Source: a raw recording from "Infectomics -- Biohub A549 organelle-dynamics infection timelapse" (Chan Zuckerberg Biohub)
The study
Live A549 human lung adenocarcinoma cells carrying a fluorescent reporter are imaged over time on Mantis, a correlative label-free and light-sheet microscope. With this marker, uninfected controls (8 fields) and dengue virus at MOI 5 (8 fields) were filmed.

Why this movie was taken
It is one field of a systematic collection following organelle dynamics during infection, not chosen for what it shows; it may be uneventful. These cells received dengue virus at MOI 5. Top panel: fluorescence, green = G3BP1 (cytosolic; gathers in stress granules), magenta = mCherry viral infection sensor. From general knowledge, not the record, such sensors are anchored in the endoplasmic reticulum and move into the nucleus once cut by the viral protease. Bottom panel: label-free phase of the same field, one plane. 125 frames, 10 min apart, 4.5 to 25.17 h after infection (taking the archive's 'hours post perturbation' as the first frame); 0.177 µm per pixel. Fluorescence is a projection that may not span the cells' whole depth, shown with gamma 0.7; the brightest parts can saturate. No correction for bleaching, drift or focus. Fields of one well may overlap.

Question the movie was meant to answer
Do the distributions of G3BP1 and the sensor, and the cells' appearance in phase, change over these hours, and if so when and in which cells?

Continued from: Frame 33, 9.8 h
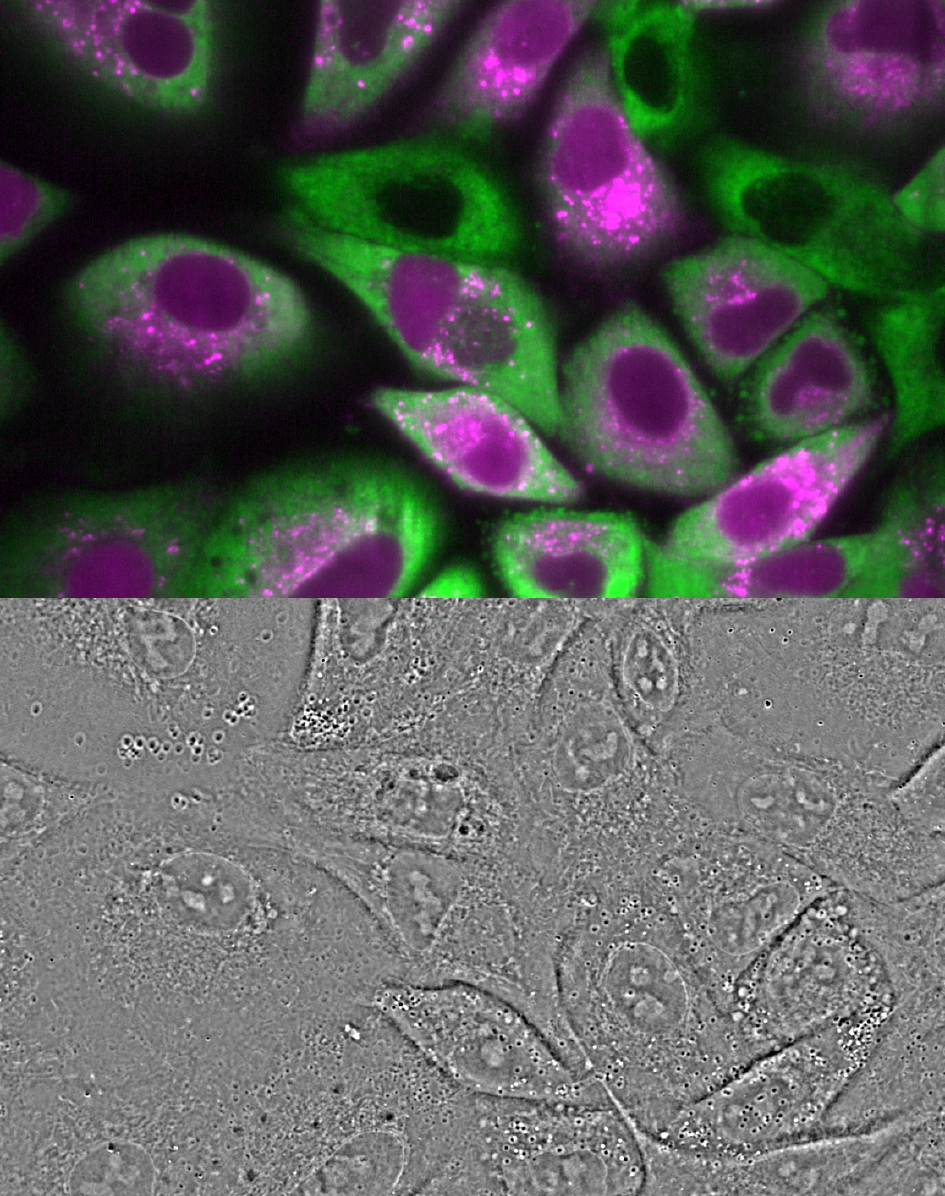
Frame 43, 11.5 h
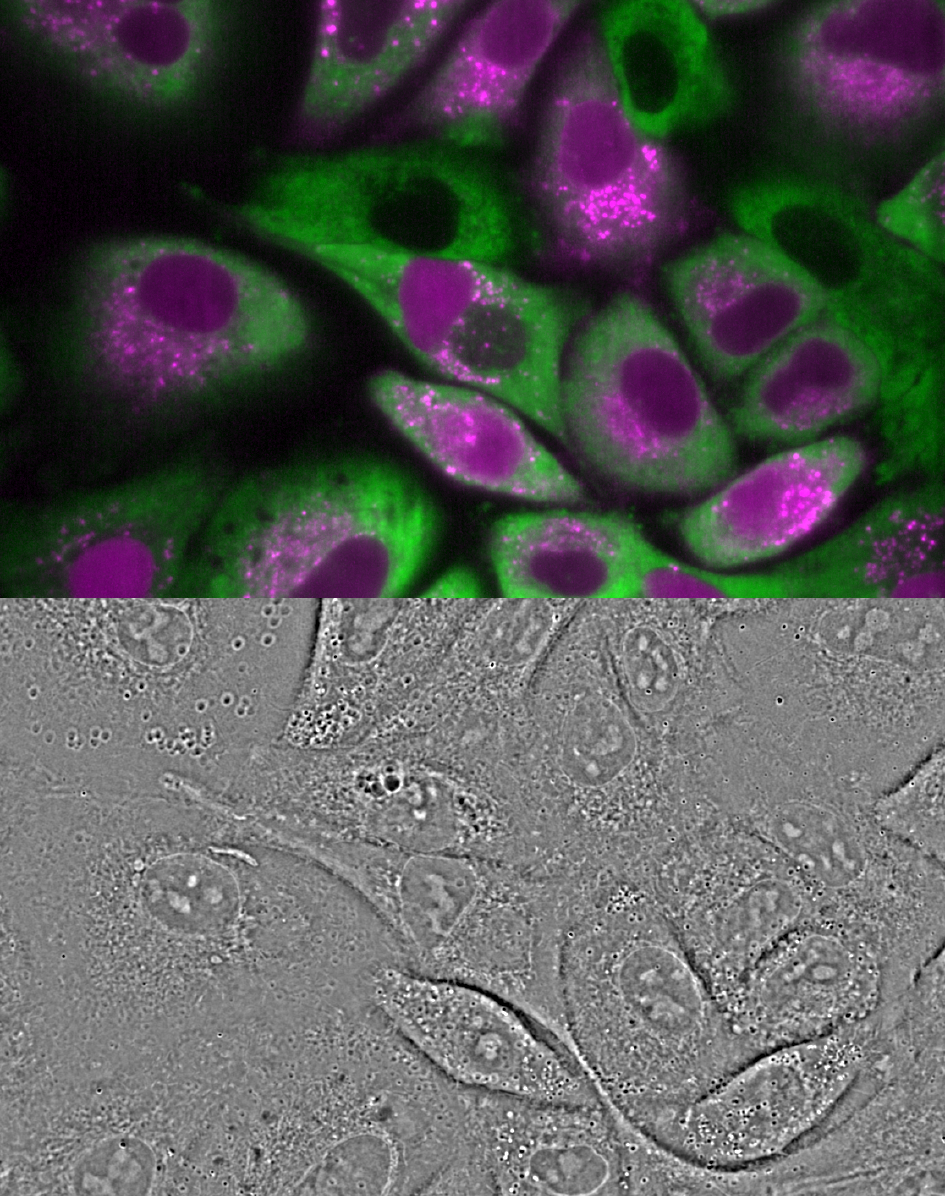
The cells are still mainly moving and competing for substrate. The sensor-rich cell below the paired sensor-bearing daughters keeps a long tip until about 11.0 h, then pulls it in by 11.2 h and becomes a compact oval by 11.5 h, probably because the tip's adhesions released under tension. Its nucleus remains recognisable, so this is not yet clear mitotic rounding. Beside it, a gap opens along the daughters' outer edge around 10.3–10.7 h, and G3BP1-rich cytoplasm of the upper sensor-lacking daughter then spreads into it. The central sensor-bearing cell draws out a long process with a blunt tip.

The older sensor-lacking cell accumulates large vacuoles beside its nucleus from 10.7 h, perhaps fused endosomes or macropinosomes; infection need not be the cause. Sensor in the oval cell gathers on one side of its nucleus, which could reflect organelle repositioning or early ER remodelling.

G3BP1-containing bodies around the lower sensor-bearing daughter fade as it spreads, favouring marginal protrusions over stress granules. Nuclear sensor keeps rising in the central and lower-left cells, where the nuclei now clearly outshine the surrounding cytoplasm, while the oval and left-hand nuclei remain near baseline. In the central cell the diffuse sensor haze outside the nucleus thins meanwhile, which fits cleaved reporter moving into the nucleus better than simple accumulation.

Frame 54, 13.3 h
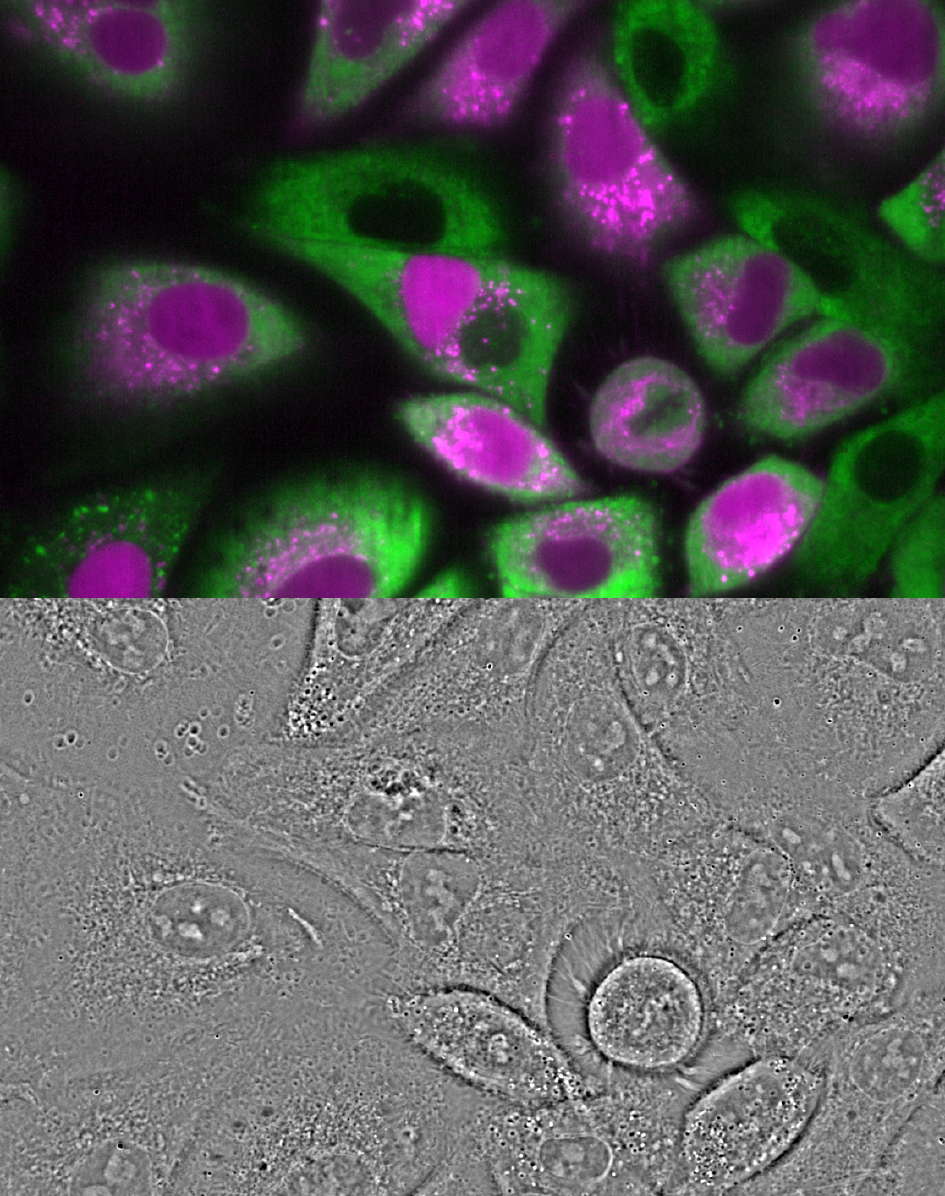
The oval cell enters mitosis, while nuclear sensor climbs in several interphase cells and lasting G3BP1 granules appear in one of them. The oval cell still has an intact nucleus at 13.0 h, with sensor vesicles drawn close to one side. By 13.3 h it is a sphere held by retraction fibres, with a dark chromosome bar ringed by sensor. The one-sided gathering noted at 11.5 h may therefore have been organelle positioning around the centrosome, weakening the ER-remodelling idea.

The central cell's nuclear sensor nearly doubles after 11.5 h as its cytoplasmic haze thins further. Sensor also climbs in the lower-left nucleus, in both compact sensor-rich cells from about 12.2–12.5 h and, from a lower start, in the left-hand cell. Viral protease cleavage is the likely cause: a similar reporter rises in dengue-infected but not mock-infected cells over these hours (PMC9640912), and nuclei in this experiment's uninfected wells stay dim. In the compact cells the puncta brighten too, so thicker bodies may add to the signal.

G3BP1 puncta appear at 12.7 h in the lower-left cell and remain through 13.3 h beside its bright nucleus, making them the best stress granule candidates so far. Dots at other cells' margins come and go, still favouring focus-dependent peripheral structures.

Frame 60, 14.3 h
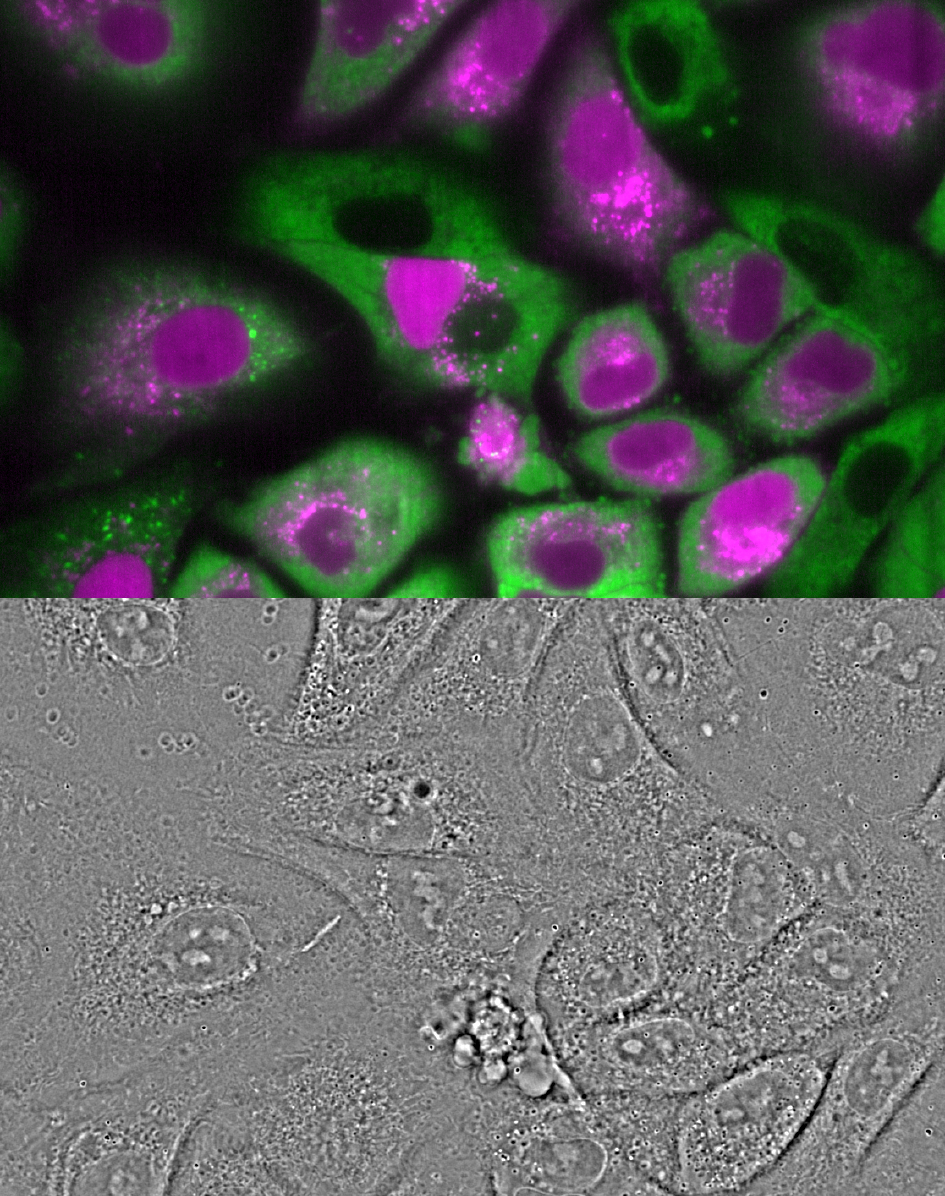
The compact oval cell, one of the cells with rising nuclear sensor, dies abruptly, most likely by apoptosis. It is intact at 14.2 h, but by 14.3 h it has collapsed into a sensor-rich remnant surrounded by phase-dense blebs, with G3BP1-containing fragments. Caspase-driven actomyosin contraction and detachment would explain this. Its earlier nuclear signal makes infection a plausible cause, but stress or accumulated reporter could explain both. The other bright compact cell survives.

Division continues nearby. The oval cell's chromosomes separate at 13.5 h, and its two daughters have reporter-holding nuclei by 14.0 h. The large cell at the lower edge rounds by 13.7 h, shows a chromosome-shaped gap at 14.0 h, is ragged and blebbing at 14.2 h, and is a smooth, spreading daughter by 14.3 h, its sister partly outside the field.

The lower-left cell's G3BP1 granules now last beyond an hour and enlarge, which supports real stress granules in a cell whose nucleus has filled with sensor. In the large left-hand cell, G3BP1 puncta appear beside the nucleus from 14.2 h, when its nuclear sensor is about twice its 11.5 h level. They are more interior than the marginal dots, but persistence must be tested.

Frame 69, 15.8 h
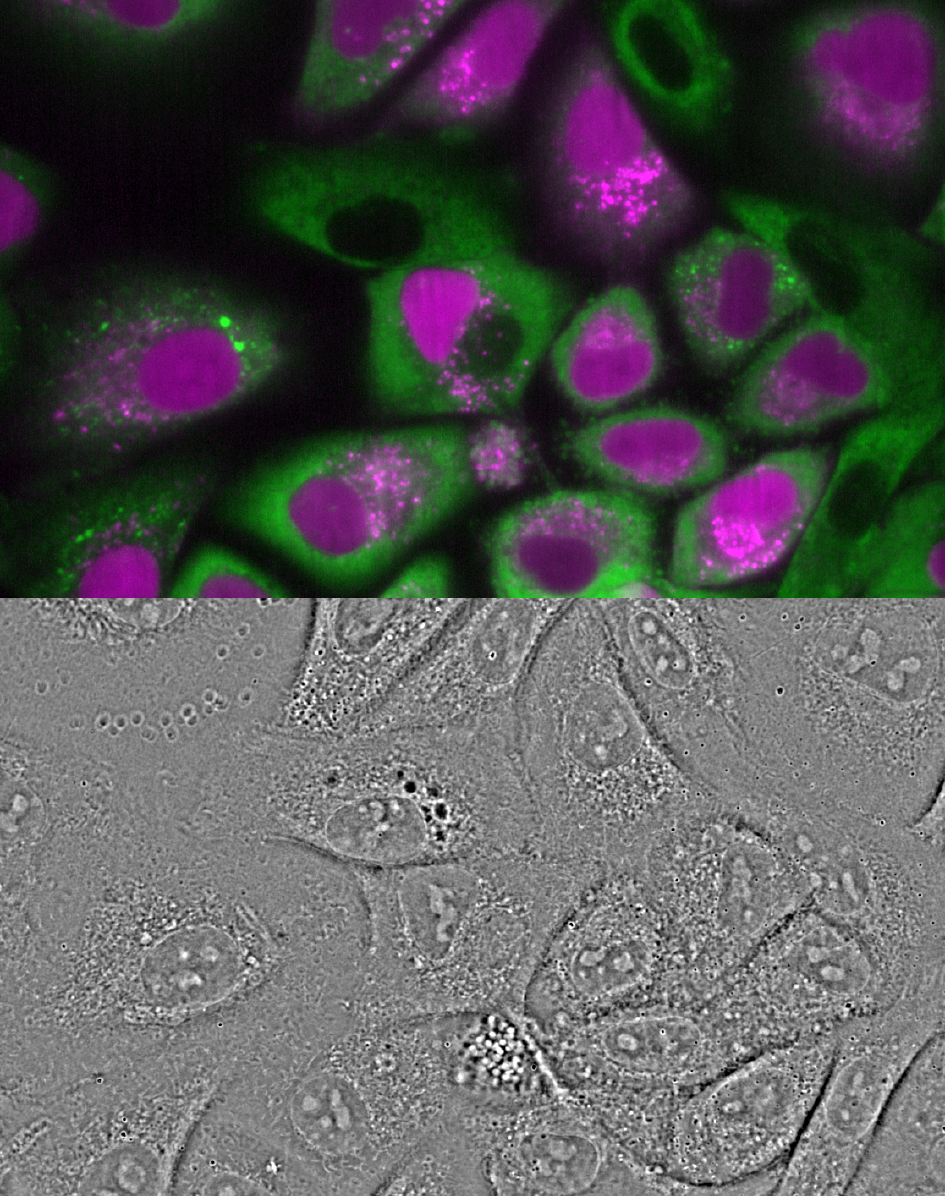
The large left-hand cell becomes the second with G3BP1 foci that pass the persistence test. Its many small puncta beside the nucleus gather by 14.8–15.3 h into fewer, larger bodies, and two round ones remain prominent at 15.8 h. Fusion of liquid-like stress granules after a block in translation initiation would explain this, although their confinement to one side also allows aggregated reporter. Its nuclear sensor is now more than twice its 11.5 h level, so the foci coincide with likely protease activity without proving that infection caused them. The lower-left cell keeps its granules around a bright nucleus. The upper sensor-bearing daughter also shows G3BP1 puncta at 15.8 h, too recent to judge.

The dead cell breaks down further: its G3BP1-containing fragments vanish by 15.2 h, leaving a refractile vesicle cluster whose sensor dims, probably through leakage, dispersal or degradation. The new lower daughter stretches toward it as its nucleus enlarges and nucleoli return.

The vacuolated sensor-lacking cell gains more vacuoles. The surviving compact cell's nuclear sensor stays high, and sensor also rises in the nuclei of the oval cell's two daughters relative to their cytoplasm.

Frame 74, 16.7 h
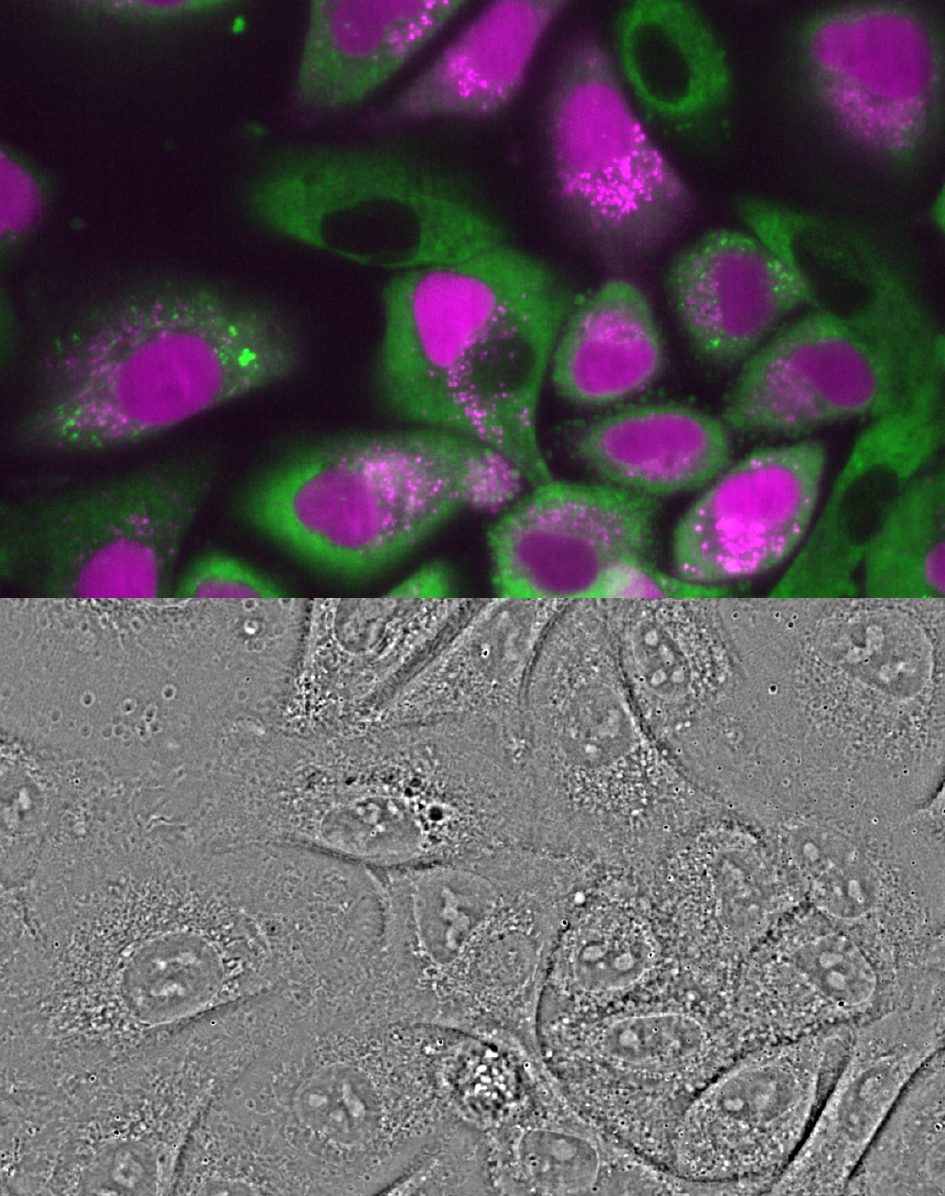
The left-hand cell's G3BP1 bodies are still remodelling: the two large ones become several smaller foci by 16.0–16.2 h, then regroup into a lobed cluster by 16.7 h. Dynamic stress granules could exchange, split and merge this way, though motion through focus could mimic the splitting. The lower-left cell's granules instead fade by about 16.5 h, leaving diffuse G3BP1, as if translation had resumed. G3BP1 puncta in the upper sensor-bearing daughter persist, making it a third candidate. The left-hand nucleus holds still more sensor than at 15.8 h; the upper daughter's has risen only modestly.

Living neighbours close around the dead remnant. The central sensor-bearing cell extends a process past it, carrying sensor vesicles downward, while the lower-left daughter's G3BP1-rich margin reaches and partly overlaps it. The remnant stays granular but looks less refractile, which may reflect degradation or early engulfment; overlap alone cannot show uptake.

The surviving compact cell's nucleus brightens and its sensor puncta spread toward its lower edge. Its puncta brighten too, so thickening may contribute. The sensor background that rises at 16.5 h does so in uninfected wells as well and is not biological.

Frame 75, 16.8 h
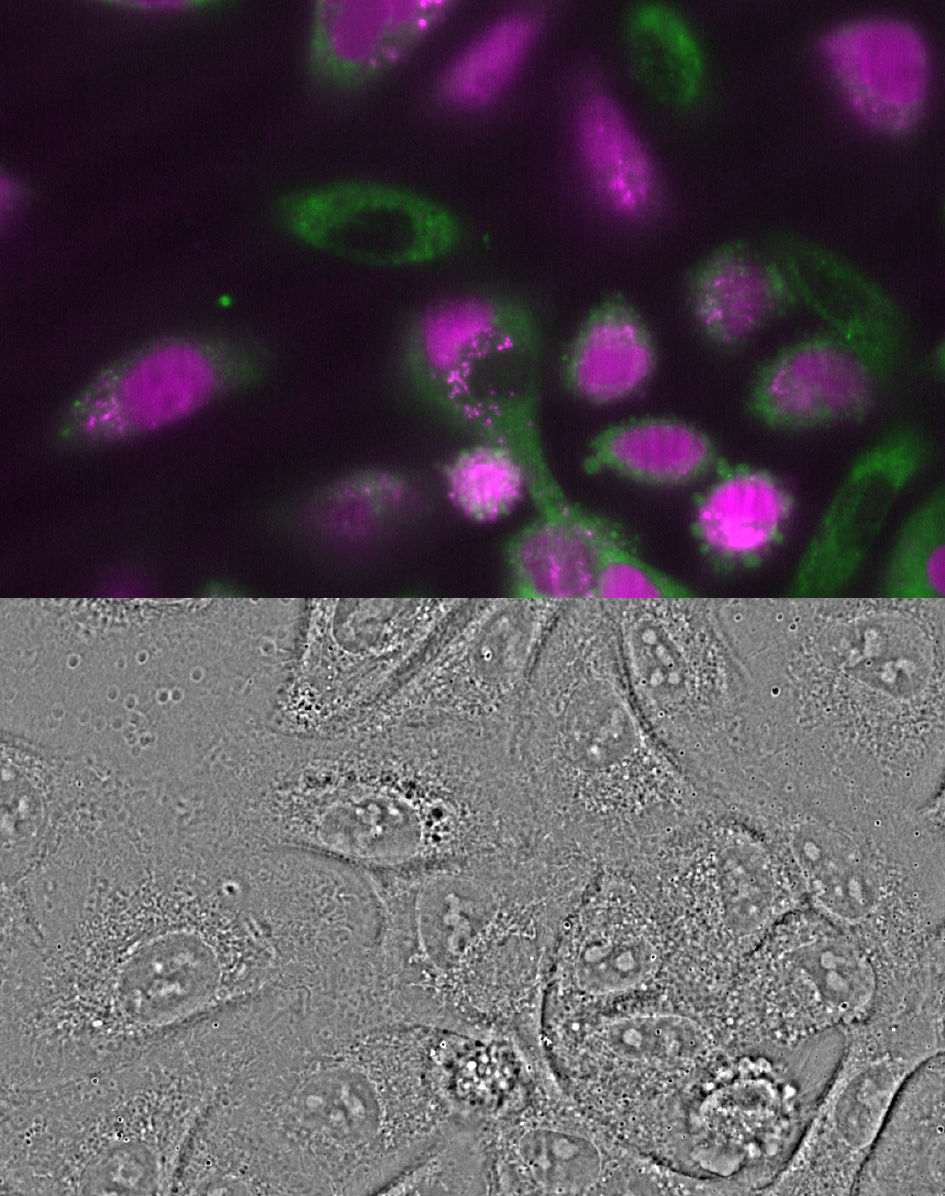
The surviving compact sensor-rich cell now collapses, probably by apoptosis. At 16.7 h it is still spread with a smooth nucleus; ten minutes later it has pulled off its upper-right substrate and become a sphere studded with phase-dense blebs, many holding G3BP1. Cortical actomyosin contraction, probably caspase-driven, would push cytoplasm outward this way. Mitosis is less likely, since blebs cover the whole surface and no chromosome bar appears. Sensor now fills the shrunken body, but compaction and possible loss of the nuclear boundary mean this is not evidence of protease cleavage. Both compact cells with early rising nuclear sensor have therefore collapsed, which fits infection-linked death, though reporter overload remains possible.

The fluorescence plane has apparently moved higher, because flat cells dim and shrink while their phase outlines barely change. The left-hand cell's missing G3BP1 bodies thus cannot be called dissolved. The older remnant shines as a raised sphere, so its earlier dimming was at least partly focal and its engulfment is less supported.

